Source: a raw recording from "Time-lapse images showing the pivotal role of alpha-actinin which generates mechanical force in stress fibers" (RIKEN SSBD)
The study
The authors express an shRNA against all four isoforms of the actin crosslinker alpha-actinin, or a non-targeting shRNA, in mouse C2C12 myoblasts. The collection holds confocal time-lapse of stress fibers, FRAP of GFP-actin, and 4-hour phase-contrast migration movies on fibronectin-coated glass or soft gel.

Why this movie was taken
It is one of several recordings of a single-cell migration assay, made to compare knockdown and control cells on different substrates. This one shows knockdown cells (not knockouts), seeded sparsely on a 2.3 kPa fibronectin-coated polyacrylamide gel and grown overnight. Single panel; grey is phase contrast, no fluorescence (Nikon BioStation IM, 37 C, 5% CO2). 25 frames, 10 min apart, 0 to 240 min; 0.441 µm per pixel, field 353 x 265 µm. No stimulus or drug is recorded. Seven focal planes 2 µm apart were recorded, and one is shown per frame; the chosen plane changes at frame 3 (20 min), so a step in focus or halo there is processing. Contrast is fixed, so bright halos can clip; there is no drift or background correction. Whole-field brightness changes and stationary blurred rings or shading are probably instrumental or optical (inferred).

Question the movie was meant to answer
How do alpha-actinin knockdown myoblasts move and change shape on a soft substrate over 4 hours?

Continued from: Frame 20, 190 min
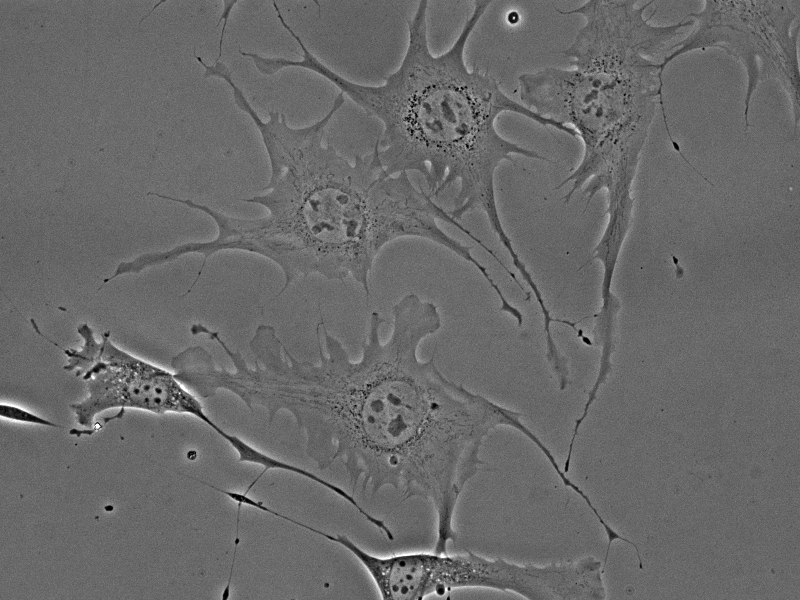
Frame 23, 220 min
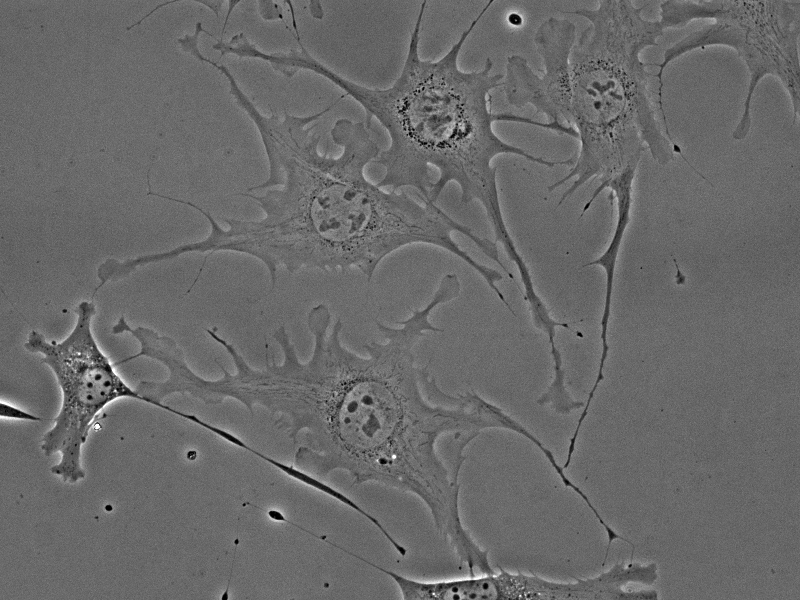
The two compact cells keep travelling at about 7–10 µm per interval, but one of their fronts is dividing. The bottom cell's nucleus moves about 22 µm toward the gap between its ragged tips, while those tips become arms reaching in opposite directions. Adhesions at the arm ends probably hold while the margin between them is drawn in by contractility, so this cell may soon be caught between rival fronts. Its side tail lets go by 210 min, and the remaining tail straightens as though under tension. That tail's far end creeps about 10 µm outward, so it is not being reeled in.

The spindle's nucleus and front advance about 30 and 25 µm as its rear empties. The thread bead follows for about 16 µm, then has almost stopped by 220 min while the thread to the cell thins. The tail is therefore no longer being reclaimed, yet the body keeps its pace, suggesting steady traction with little load behind.

The lower cell extends a new left arm about 30 µm behind the departing neighbour, yet its nucleus moves only about 11 µm. The right-hand cell's long arm narrows at its base while sheets spread from both flanks, perhaps competing for the same membrane and actin.

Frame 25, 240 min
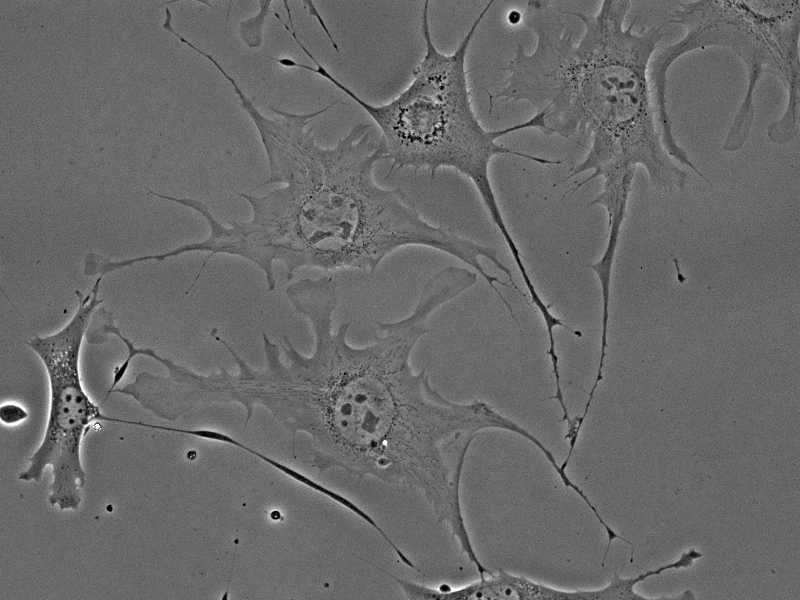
The topmost cell now appears to leave the crawling state and enter mitosis. Its nucleoli, still distinct at 210 min, break up and disappear by 240 min as the nucleus turns mottled and shrinks in outline within a ring of crowded granules. At the same time its upper-left arm shortens about 29 µm to a dark knot, flank lobes withdraw and the body contracts. Loss of nucleoli fits prophase, and cells elsewhere disassemble adhesions and retract before dividing (PMC6122981), so cell-cycle control probably drives this retraction. The movie ends before rounding or division, so contraction with nuclear damage remains possible.

The two compact cells keep moving, but more slowly. The bottom cell stretches between its upper and lower arms, which each lengthen by about 12 µm, and its nucleus moves 15 µm toward the lower arm with its tail still out. The spindle's nucleus, now partly out of view, gains about 11 µm as the broad front in view narrows to a thin arm. Its rear thread persists faintly at 230 min; by 240 min only a stub remains, and the bead rounds up where it stopped. The larger piece severed by 180 min also shortens and rounds. These tails probably broke when carrying little load.

The lower cell broadens two upper lobes, yet its nucleus stays put. Over four hours, then, these knockdown cells protruded and contracted vigorously; only cells with a dominant front travelled far. Without a control in the field, neither behaviour can be assigned to alpha-actinin loss.

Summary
Crawling requires a front that extends on new adhesions, myosin-driven contraction that brings up the body, and a rear that lets go. These knockdown myoblasts performed all three, but usually at several sites at once. From 0 to 60 min the broadly spread cells made and collapsed lamellae on opposing arms while their nuclei rocked. From 30 min onward, lamellar patches repeatedly travelled out along thin arms and collapsed near the tips.

Two compact cells behaved differently. The spindle lost a rear anchor at 80 min, moved about 30 µm in one step by 120 min, stayed tethered by one long thread until that broke by 180 min, and ended about 170 µm from its start. The bottom cell travelled about 100 µm after 60 min, passing the spindle and the lower cell, until opposing arms stretched it by 240 min.

The lower cell rocked but also drifted: its nucleus ended about 34 µm from its start, more than half of that after 150 min, and its long left arm probably collapsed by 190 min before a new one grew. The topmost cell lost its nucleoli and retracted between 220 and 240 min, probably entering mitosis.

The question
The movie answers partly. On soft gel, these knockdown cells change shape continually: arms branch, lamellae form and collapse within 10–30 min, and tails thin to beaded threads. Movement varies. Comparing 0, 120 and 240 min shows large spread cells drifting only about 10–35 µm, while the spindle crosses much of the field; the 60 and 240 min frames show the bottom cell's journey. Travel accompanied a dominant front and a contracting rear. Few cells were followed, several touched neighbours, one was probably preparing to divide, and one imaged plane shows neither actin nor adhesions. Control cells in two recordings on the same gel also held out several arms or long tails, and beaded threads broke there too, but the main cell in each divided, so they give no fair measure of travel. What alpha-actinin loss or softness changes cannot be read from this movie.

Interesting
1. Lamellar patches travel along thin arms (right-hand cell, 30–60 and 130–190 min) at about 1.6–2.5 µm/min. They could be actin waves carrying membrane and cytoplasm from the body; actin waves in neurites move at 2–3 µm/min and recur two or three times an hour (PMC5741660). Motion is clear; mechanism is a guess. Image LifeAct with a membrane marker, then inhibit Arp2/3.

2. Tails often break, leaving knots or fragments that round up (120, 180 and 240 min). Far adhesions may outlast the thinned thread, suggesting slow adhesion turnover. I am fairly sure of breakage, unsure of cause, and unsure that it is special to the knockdown. Image paxillin in knockdown and control cells, with traction force microscopy to measure tail load.

3. Compact cells with smaller-looking nuclei (about 20 µm across in the bottom cell) travelled; flat cells with broad nuclei (almost 30 µm in the lower cell) mostly did not. Knockdown level, ploidy, cell-cycle stage or differentiation state could differ, or spreading itself may flatten nuclei and multiply opposing adhesions. The contrast is clear but rests on two travellers. Measure alpha-actinin, DNA content and myogenic markers in the same tracked cells, and confine spreading on micropatterned lines.

